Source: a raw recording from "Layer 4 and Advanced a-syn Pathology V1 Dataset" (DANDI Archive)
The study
Alpha-synuclein preformed fibrils, which seed Lewy-like aggregates, were injected into mouse primary visual cortex (V1), and neuronal calcium was imaged there in vivo: in layer 4 of Scnn1a-Cre:GCaMP8s mice at 3-6 months, and in Thy1-jRGECO1a mice at 11-13 months.

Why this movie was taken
One of many recordings made to follow cortical activity at an advanced stage. Live Thy1-jRGECO1a mouse 1214, V1, 11 months after injection; the file does not say whether it received fibrils or was a control. It is a visual stimulation run (DG, read as drifting gratings); stimulus times are not stored. Two-photon imaging of jRGECO1a, a red calcium indicator in excitatory neurons that brightens when they fire; it does not label aggregates. Left: fluorescence. Right: dF/F of the same field against each pixel's 30th percentile in this clip, 0% (black) to +74% (white); fine speckle is noise and embossed edges are tissue motion. Raw frames 890-1489 of 1500 at 10 Hz, 4 averaged per frame: 150 frames, 0.4 s apart, 0 to 59.6 s. Frames were rigidly aligned and smoothed in time and space, so brief events are blurred. Spatial scale not recorded; the view may be rotated or mirrored. The clip was not chosen for its content.

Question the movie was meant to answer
What calcium activity, if any, do the labelled V1 neurons show during this visual stimulation run, where in the field and when?

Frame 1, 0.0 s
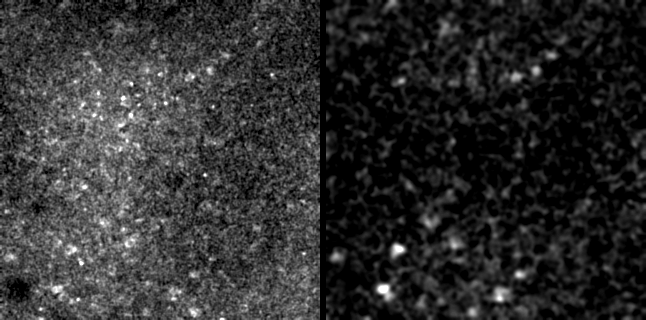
The tissue is the visual cortex of a living mouse, where excitatory neurons carry jRGECO1a. When one of these neurons fires, voltage-gated channels admit calcium, the indicator binds it and brightens, and the signal then fades over hundreds of milliseconds as pumps and buffers clear the calcium. In healthy V1, many such cells prefer particular grating orientations and directions, so drifting gratings normally recruit sparse, changing subsets. The run asks how this circuit behaves 11 months after injection; aggregates are unlabelled, and this animal may be a control.

Activity is already sparse and uneven. A handful of compact, probably somatic spots stand well above their own baselines, the two strongest in the part of the field near a dark, unlabelled gap that is probably a blood vessel. Several weaker ones lie among and beside them, and a short row of moderate spots sits in the opposite part of the field. Many bright puncta in the fluorescence view, especially in the dense cluster, show little dF/F, so their brightness probably reflects resting indicator or indicator trapped in lysosomes, which is reported in Thy1-jRGECO1a mice [PMC6181368], rather than firing; lipofuscin is also possible. One frame cannot show whether the active cells are rising or decaying, or whether a grating is on.

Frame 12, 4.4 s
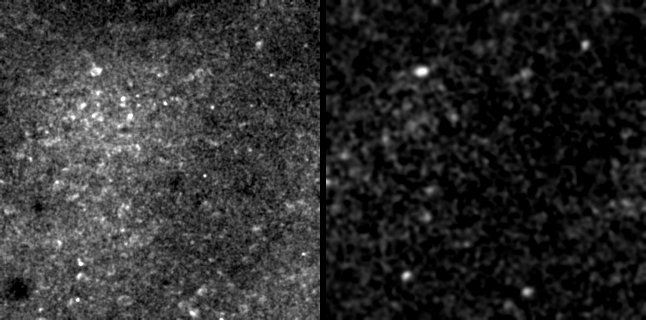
The active set has turned over almost completely. The two strong cells near the presumed vessel fade separately, one by 1.6 s and the other largely by 2.4 s. A neighbour between them and the dense cluster peaks at 2.4 s and is gone by 3.6 s. These seconds-long transients probably reflect short spike bursts followed by calcium clearance, although smoothing blurs their onsets. The row in the opposite part of the field, already raised at 0.0 s, strengthens to more than half the dF/F range at 0.4 to 0.8 s with a source at its cluster end, then goes quiet by 1.6 s.

A cell at the edge of the dense cluster stays active from 1.6 to 2.8 s and is fading by 3.6 s, so that region is not all inert. Two cells along the border at the vessel's end of the field fire in turn, one strongest near 2.0 s and the other near 4.0 s. Now a different cell beyond the cluster is strongest, with a ring-like body in fluorescence that supports a soma, and only a few others are active.

Such staggered recruitment could reflect changing gratings or spontaneous firing; without stimulus times they cannot be separated. Slight focus shifts may also contribute, since the resting texture changes too.

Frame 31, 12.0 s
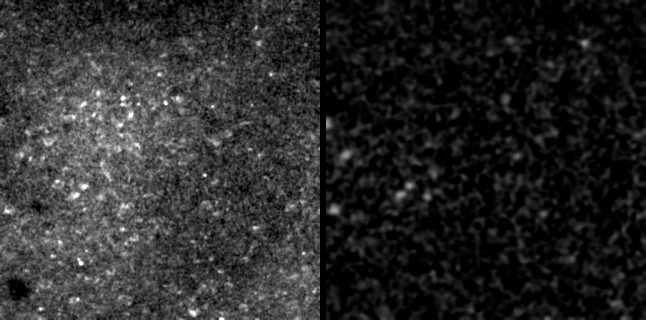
The cortex passes one more pair of bursts, falls quiet, then a new set of neurons fires near the edge of the field. The ring-like soma has lost most of its signal by 5.6 s and is near baseline by 6.8 s, as expected if spiking stopped and calcium was cleared; a cell between cluster and vessel is briefly active at 4.8 to 5.2 s. Two neurons on the far side of the field from the presumed vessel then rise together to near the top of the dF/F range at 6.0 to 6.4 s, one of them a ring-like soma, and both are weak by 7.2 s. Such near-coincident firing suggests shared input, though two cells can also coincide by chance. Little stands out from 8.0 to 10.0 s.

A cell at the vessel-side border is strongly active from 10.4 to 11.6 s, with a second border cell weaker beside the small vessel's side of the field, and by 12.0 s the first has dropped to a modest remnant. Now a close-set group between the dense cluster and the vessel is modestly active, including two adjacent cells that also brighten in raw fluorescence. Shared input could explain this, but so could chance. Most bright puncta in the cluster stay bright with little dF/F, supporting a largely resting signal there.

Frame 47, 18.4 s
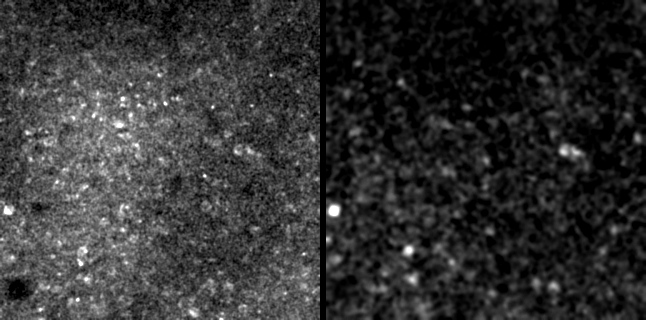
The cortex goes from a lull to separate bursts on opposite sides of the field. The group between the dense cluster and the vessel fades by 13.2 s, and little fires through 14.0 s. On the far side from the vessel, two well-separated neurons then rise at 15.2 s and are strong at 16.0 s. One is nearly spent by 17.2 s, while the other, at the field border, stays near the top of the range until 17.2 s and declines gradually to a modest remnant at 18.4 s. Unequal spike bursts would explain these different durations.

Now activity spans both sides: a cell at the vessel-side border exceeds the dF/F range, a ring-like soma and a neighbour near the vessel are active, the neighbour already past its 18.0 s peak, and a close pair lights up opposite. The border cell is the one that fired near 11 s, and the ring-like member of the pair is the far-side soma that fired near 6.4 s, so some cells are re-recruited. This may reflect a grating change or spontaneous co-firing. The diffuse rise on the vessel side could be neuropil activity; a focus shift may contribute.

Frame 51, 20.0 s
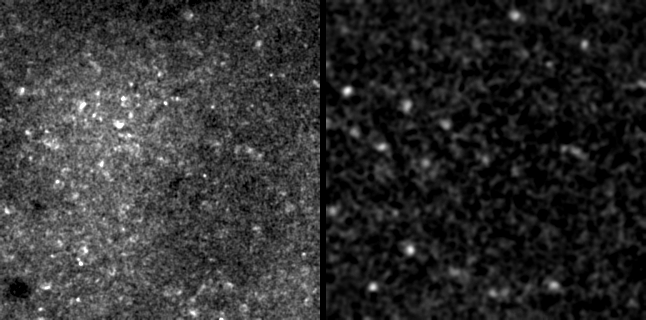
The cortex recruits its most widespread set of neurons so far, then the earliest members fall quiet. The opposite-side pair and the ring-like soma near the vessel strengthen at 18.8 s, while the soma's weaker neighbour fades. By 19.2 s at least eight compact, separated sources are active across the field, including a new cell beside the vessel, one on the vessel-side border beyond the dense cluster, and one in mid-field. Near-coincident firing over such distances suggests shared drive, perhaps a grating change or an arousal or locomotion shift, but none of these was recorded here.

The strongest border cell stays high through 19.6 s and drops to about half by 20.0 s, consistent with calcium clearance once its burst ends. The pair has also largely faded, whereas the ring-like soma and the border cell beyond the cluster decline more slowly. Cells in the dense cluster and at the far edge brighten late, so recruitment is staggered. The diffuse rise has not vanished: it weakens on the vessel side but strengthens around the cluster, as shifting neuropil activity could do. Resting texture changes little here, so a focus shift is a weak explanation for this turnover.

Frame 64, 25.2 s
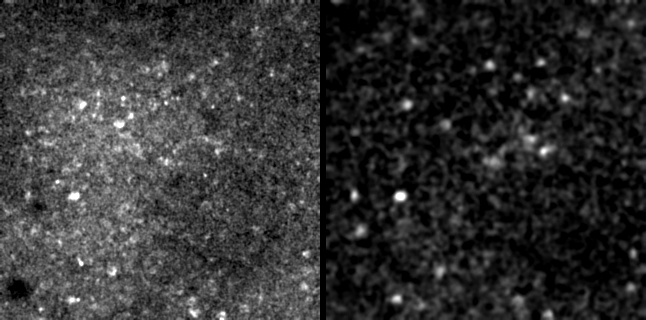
The cortex falls almost silent, then re-engages through a relay of different neurons. Only weak remnants persist at 20.8 s and almost no compact source at 21.6 s, although the diffuse signal rises briefly then. The strong vessel-side border cell fires again at 22.4 s, alongside the ring-like member of the opposite-side pair, which has now fired three times. The ring-like soma is the first to drop, by 23.6 s, and another, also away from the vessel, takes over briefly at 23.2 to 23.6 s. The border cell is at its height from 22.8 to 23.2 s and has lost about half its signal by 24.4 s.

A neuron in the dense cluster reaches the top of the dF/F range at 24.0 to 24.8 s, then falls, so at least this bright punctum is an active cell rather than purely resting signal. A second cluster neuron and one member of the diagonal row seen at the start fire with it. Now a neuron between cluster and vessel dominates, with a loose mid-field group modestly active. That group is partly diffuse, and the resting puncta change slightly, so neuropil or focus shift may contribute.

Lulls near 9, 14 and 21.6 s could reflect gaps between gratings or drifting brain state; three are too few to establish a rhythm.

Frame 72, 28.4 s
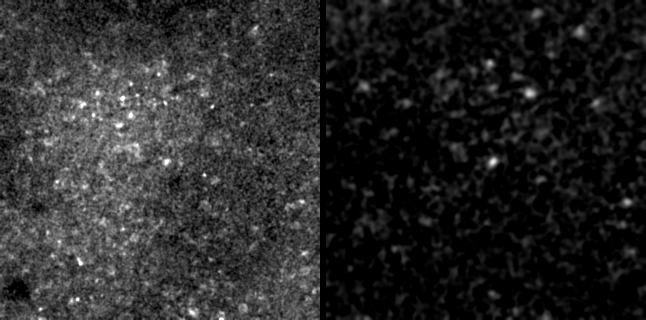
The cortex hands activity from one set of neurons to another, then quiets again. The dominant neuron between the dense cluster and the vessel stays strong through 26.4 s, is fading at 26.8 s and is only a remnant at 27.2 s, as an adjacent source rises, peaks near 27.2 s and is nearly gone by 28.0 s. Both are visible at 26.8 s while the mid-field source holds its position, so these are probably two neurons rather than one displaced by motion.

A tight trio near the corner opposite the vessel builds from 26.0 to 26.8 s, joined at 26.8 to 27.6 s by a diagonal row of compact sources leading toward the cluster. This is the same row that was active in the first second. One member fired without the rest at 24.4 s and some look crescent- or ring-shaped, so the row is probably separate somata with shared input rather than segments of one neurite. A cell just below the row peaks last, at 28.0 s.

The mid-field patch gives way to one compact source that stays bright through 28.4 s, probably a soma with sustained spiking. Few others remain active, but the irregular lulls still establish no stimulus rhythm.

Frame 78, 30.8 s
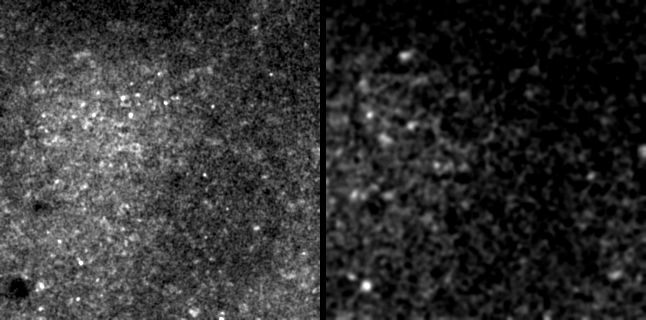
The cortex goes from another near-silent spell to a regional rise on the side holding the dense cluster and the presumed vessel. The mid-field soma loses most of its signal by 29.2 s, as calcium is cleared. A different neuron, toward the opposite side, is briefly active at 29.2 to 29.6 s, and a source between cluster and vessel at 29.6 to 30.0 s.

A cell beside the vessel appears at 29.2 s and climbs to become the strongest source by 30.8 s. From 30.4 s several compact sources join it around the cluster; one near the border peaks then and weakens, while others still rise, so recruitment is again staggered.

The surrounding tissue brightens steadily too, which could be neuropil activity from shared input or an arousal change. However, the resting puncta change more than usual from 30 s, so a focus shift probably contributes, perhaps even to the slow rise of the vessel-side cell. The opposite side stays mostly quiet.

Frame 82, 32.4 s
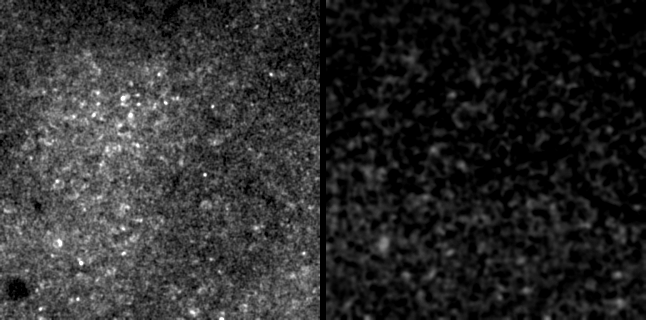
The regional rise spreads, peaks and fades, leaving few active neurons. The cell beside the vessel is still strong at 31.2 s, has lost about a third of its signal by 31.6 s and is mostly spent by 32.0 s. A neuron between vessel and cluster overtakes it, standing out from 31.2 to 31.6 s, while a close pair at the cluster's edge and scattered cells across the vessel's end of the field join at 31.2 to 31.6 s. The diffuse brightening also extends along that end, but hardly reaches the corner opposite the vessel, as regional input to cells and neuropil would produce.

Most signals weaken together from 31.6 to 32.4 s, unlike the earlier cell-by-cell fading. Loss of a common drive followed by calcium clearance could explain this: the strongest neuron loses about half its signal in 0.4 s, which this indicator can follow, since half-decay times of 110 to 180 ms are reported in Thy1-jRGECO1a V1 neurons [PMC6181368]. A dark, probably vascular line also emerges on the opposite side and resting puncta change, so a focus shift probably contributes. The ring-like soma that stays faintly raised between vessel and cluster may be entering focus rather than firing.

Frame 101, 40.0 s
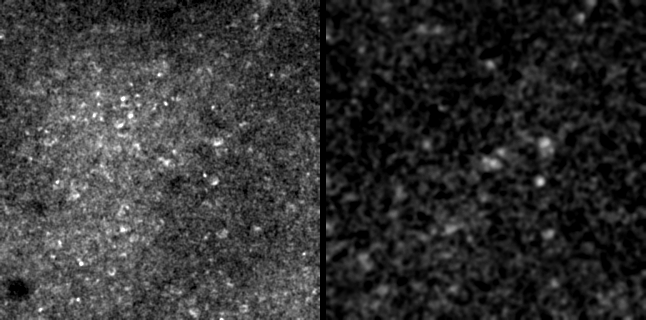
The cortex restarts on the vessel side, falls nearly silent, then re-engages in mid-field and beyond. At 33.6 s separate neurons are active near the vessel-side border, at the dense cluster's edge and below the cluster, and another is strong along the border on the vessel's end of the field. The first is gone by 34.8 s, whereas the cluster-edge cell remains strong and a neuron near the vessel peaks at 34.4 to 34.8 s. The far border cell weakens at 34.8 s but is strong again from 36.0 to 36.8 s, suggesting two spike bursts from one neuron.

Activity drops to weak remnants by 38.8 s. A neuron on the side away from the vessel then flares almost alone, reaching near the top of the dF/F range at 39.2 to 39.6 s, and brightens clearly in raw fluorescence. Now it is fading, while a mid-field pair and a compact cell beside a resting punctum rise. The punctum holds its position, which argues against sideways displacement. Two sources in this group were already faint at 37.6 s, so recruitment is again staggered, perhaps by shared input. Resting texture stays steady here, so a focus shift is unlikely to explain these changes.

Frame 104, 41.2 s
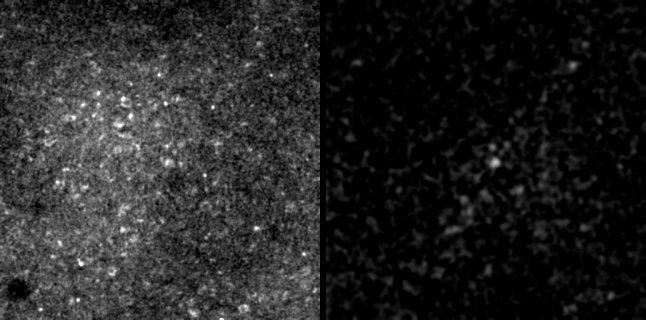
The cortex narrows from a distributed bout to one main neuron, again handing activity between cells. The sources farther from the vessel drop out first: one is almost lost by 40.4 s, while the compact cell beside the steady punctum weakens then and leaves only a smear by 40.8 s. As they fade, the mid-field neuron strengthens to a peak near 40.4 s, and a source on its vessel side rises. With an elongated source that was already active, they form a loose diagonal row toward the vessel, suggesting shared input or possibly parts of connected processes.

By 41.2 s the row is only remnants, while the mid-field neuron holds its position and stays clearly raised, as longer spiking or slower calcium clearance would explain. A small neighbour brightens only briefly at 40.8 s.

The diffuse signal also drops over about a second, perhaps as neuropil input ebbs. Losses within 0.4 s need no special cause, because calcium clearance in Thy1-jRGECO1a V1 neurons is faster than that, with half-decay times of 110 to 180 ms reported [PMC6181368].

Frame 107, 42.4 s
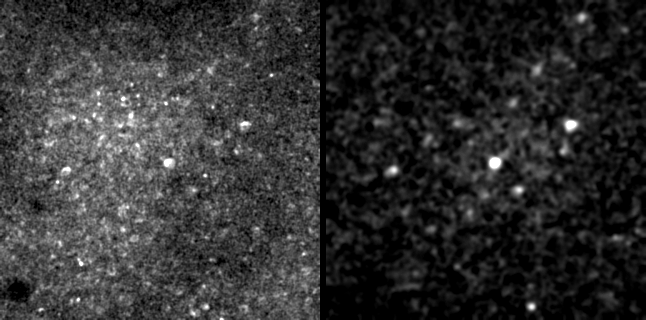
The cortex leaves its lull as the mid-field neuron fires again and others join across the field. Its signal rebounds from 41.2 to 41.6 s and exceeds the dF/F range by 42.0 s, so renewed spiking loads calcium before the previous transient has cleared. This weakens the earlier reading of simple slow decay.

A neighbour, faint at 41.2 s, rises with it, peaks at 42.0 s and is already falling at 42.4 s, probably after a shorter burst. A neuron on the side away from the vessel and another between cluster and vessel appear weakly at 42.0 s and are strong now, with weaker sources near two borders. This staggered spread suggests shared drive, perhaps a grating or arousal, though neither is recorded.

The diffuse rise may be neuropil activity. Some resting ring-like somata fade, so focus shift may contribute, but the mid-field neuron brightens in place in raw fluorescence too, supporting real firing.

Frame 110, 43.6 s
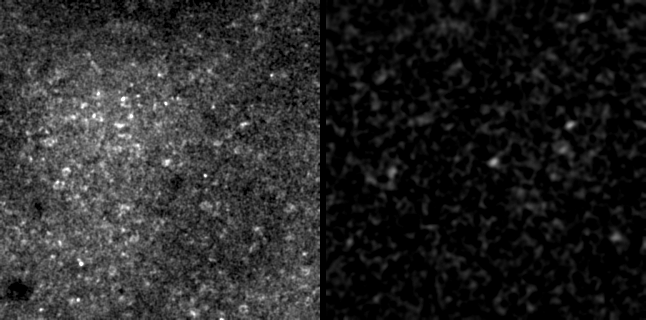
The cortex winds this bout down in two steps: individual neurons drop out first, then the remaining ones fade together. The mid-field neuron's briefer neighbour has lost most of its signal by 42.8 s. The mid-field neuron and the strong cell away from the vessel stay bright longer, begin to decline in place by 43.2 s and are at about half their peak now, probably because spiking tapered off and calcium was cleared. The neuron between cluster and vessel instead strengthens slightly at 42.8 s as an adjacent source rises, outlasting the border cell at the vessel's end of the field, which fades by 43.2 s. Recruitment was therefore still staggered while others decayed.

Most signals, including the diffuse background, then fall together over 42.8 to 43.6 s, in every part of the field. Withdrawal of a shared drive would fit, whether a grating or brain state. The resting texture stays steady through this fall, unlike near 32 s, so a focus shift is a weaker explanation here; a change in overall brightness cannot be excluded.

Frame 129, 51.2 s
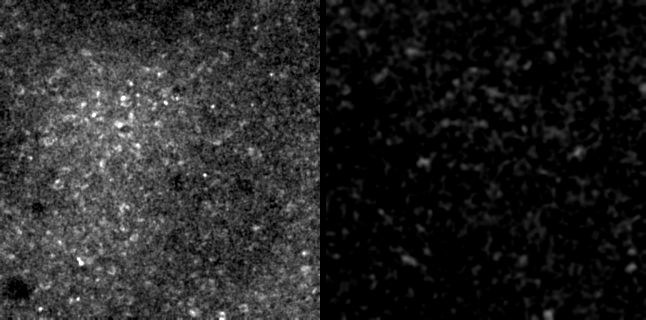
The cortex stays nearly quiet at first, then passes strong firing between widely spaced neurons before falling silent again. After weak activity at 44.8 s, the cell beside the steady resting punctum that fired near 40 s fires again, strongest at 45.6 s, with a neuron at the vessel-side border just behind it at 46.0 s. By 47.2 s both are down, and the recurrent vessel-side border cell, last strong near 23 s, exceeds the dF/F range from 46.8 to 48.0 s and brightens clearly in raw fluorescence, supporting real calcium entry.

By 48.8 s that neuron is a modest remnant, while a cluster neuron, another near the border at the vessel's end and a weaker one at the opposite border are active. At 50.0 s the first two of these are weak and a compact neuron just beyond the cluster dominates; it too is gone by 51.2 s. Declines lasting about 1.2 to 1.6 s are slower than clearance alone should be, with half-decay times of 110 to 180 ms reported in Thy1-jRGECO1a V1 neurons [PMC6181368], so spiking probably tapered rather than stopped at once.

The diffuse rise at 47.2 s could be neuropil input; a focus shift remains possible. No stimulus rhythm emerges.

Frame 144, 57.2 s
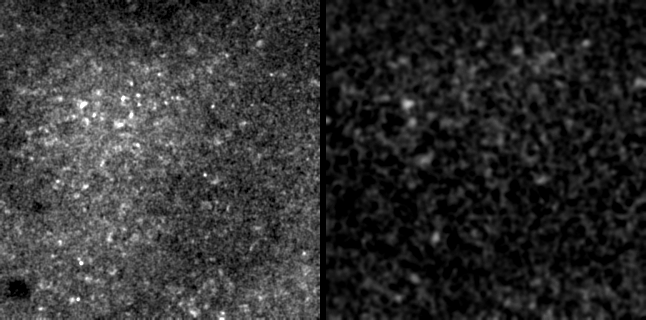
The cortex stays mostly quiet, broken by one brief, scattered bout and then a modest re-engagement in the dense cluster. After near-silence at 52.0 s, a neuron near the vessel, the recurrent vessel-side border cell and one toward the opposite corner are active together at 53.2 s. The first two also stand out in raw fluorescence, supporting real calcium entry. All three are at or near baseline by 54.4 s, as expected after short bursts and calcium clearance.

The rise at 55.2 s is mainly diffuse, with few distinct somata, and is gone by 56.0 s, when one far-side source is weakly active; it strengthens alone to 56.8 s. This source and the corner one at 53.2 s both belong to the diagonal row that fired together near 0.4 and 27 s, so their separate firing supports distinct neurons there. Now a cluster neuron is strongest and brightens in raw fluorescence too, again showing that some bright cluster puncta are active cells. Weaker sources are scattered across the field.

The diffuse signal rises and falls repeatedly; this could be neuropil input, but shifting resting texture makes focus or brightness changes equally plausible.

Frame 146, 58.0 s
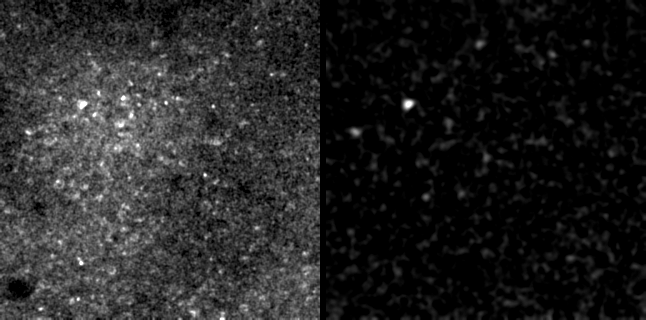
The cortex concentrates its activity in one cluster neuron while the weaker, scattered participants drop out. That neuron climbs steeply between 57.2 and 57.6 s, reaching near the top of the dF/F range, and holds there at 58.0 s. It is the same cluster neuron that was strong near 24 s. Calcium entry from continued spiking is probably keeping pace with clearance, although smoothing could prolong a short burst. It stays in place and remains bright in raw fluorescence even as several neighbouring puncta dim, so real firing explains its signal better than a general brightness change.

The source just beside it is almost lost by 57.6 s, and most of the other sources seen at 57.2 s fade too. A neuron at the vessel-side border, faint at 57.6 s, strengthens at 58.0 s and also appears in raw fluorescence, so recruitment is again staggered.

The diffuse signal ebbs over both steps in every part of the field, as declining neuropil input would produce. The resting texture and the vessel outline stay steady here, so a focus shift is not needed to explain it, though overall brightness could have changed.

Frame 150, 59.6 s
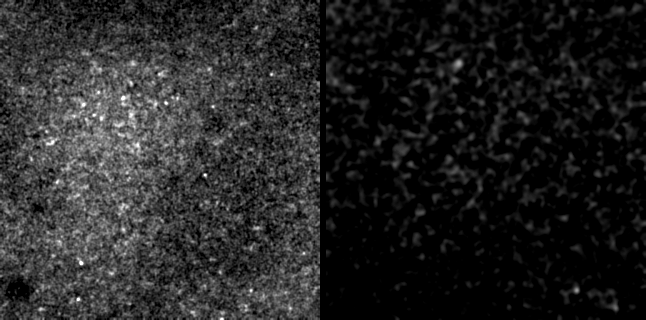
The cluster neuron winds down and clears its calcium, and the cortex ends the clip almost silent. Its signal declines in place from 58.0 s, through about 70% of that level at 58.4 s and 40% at 58.8 s, to near baseline by 59.2 s. This graded fall over roughly a second is slower than calcium clearance alone should be in these neurons, so its spiking probably tapered, with smoothing stretching the decline. The vessel-side border neuron weakens alongside it and is gone by 58.8 s, probably after a shorter burst.

Now a compact source beyond the cluster, away from the vessel, is modestly raised. It was faint in the same place at 59.2 s, so a new neuron may be starting to fire, but the clip ends before this can be tested. The diffuse rise around it could be neuropil input, yet the last frame is noisier because smoothing has fewer frames to draw on there, so noise is at least as likely.

Over the minute, firing stayed sparse, staggered and widely distributed, without a demonstrable grating rhythm.

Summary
Spiking in excitatory V1 neurons admits calcium, which brightens jRGECO1a until pumps and buffers clear it. In this movie, small, changing sets of neurons fire for about one to a few seconds, with quiet spells between, such as near 9, 14, 21.6, 32.4 and 38.8 s. Early activity near the presumed vessel turns over by 4.4 s, and two far-side neurons burst at 6.0 to 6.4 s. A widespread bout builds from 18.0 s, reaches at least eight separated sources at 19.2 s, and is fading by 20.0 s. A diagonal row active in the first second fires again near 27.2 s. Another rise, with diffuse brightening, spreads from the vessel and cluster side from 30.4 s and has faded by 32.4 s. A mid-field neuron peaks near 40.4 s, fires again by 42.0 s and is at half strength by 43.6 s. Later activity is mostly isolated, including the recurrent border cell at 46.8 to 48.0 s and a cluster neuron at 57.6 to 58.0 s, which declines over about a second. Shared input probably contributes to the larger bouts; a focus shift probably exaggerates the one near 31 s.

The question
Partly answered. The labelled neurons show sparse, staggered calcium transients distributed across the field, in the dense cluster, near the vessel, in mid-field and at the borders. The clearest are the widespread set at 18.4 to 19.2 s, the mid-field neuron at 42.0 s, the vessel-side border cell at 47.2 s and the cluster neuron at 57.6 to 58.0 s; the last three also brighten in raw fluorescence. Near-silence of compact sources at 21.6 and 32.4 s shows the contrast. Without stimulus times, the movie cannot show whether gratings drove these events, or any cell's tuning; no regular rhythm emerges, and a spontaneous run from the same mouse shows similarly sparse activity with one larger bout. With treatment unknown and no matched control, it says nothing about an effect of fibrils.

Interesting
1. Some neurons fire repeatedly while others appear once. The vessel-side border cell is strong near 11, 18.8, 23 and 47 s, and weaker at 53.2 s. It could be stimulus-tuned, intrinsically excitable or abnormally active. Recurrence is clear, its cause unknown. Extract traces from the full run and align them to grating times and spontaneous recordings.

2. A few tiny, sharp puncta, including one in mid-field and several in the dense cluster, keep their position and brightness through the minute. Indicator accumulated in lysosomes is reported in Thy1-jRGECO1a mice [PMC6181368] and is the leading guess; lipofuscin is also plausible in an old animal. Their steadiness is clear, their identity untested. Test with emission spectra, unlabelled littermates and lysosomal and phospho-synuclein staining.

3. Diffuse signal rises with somatic bouts, then falls over about a second near 32 and 43.6 s. Arousal-linked neuropil input could do this. Resting texture changes near 32 s but not near 43.6 s, so focus shift cannot explain both, though brightness changes remain possible. Record pupil and running, and add a calcium-insensitive structural label to measure axial motion.

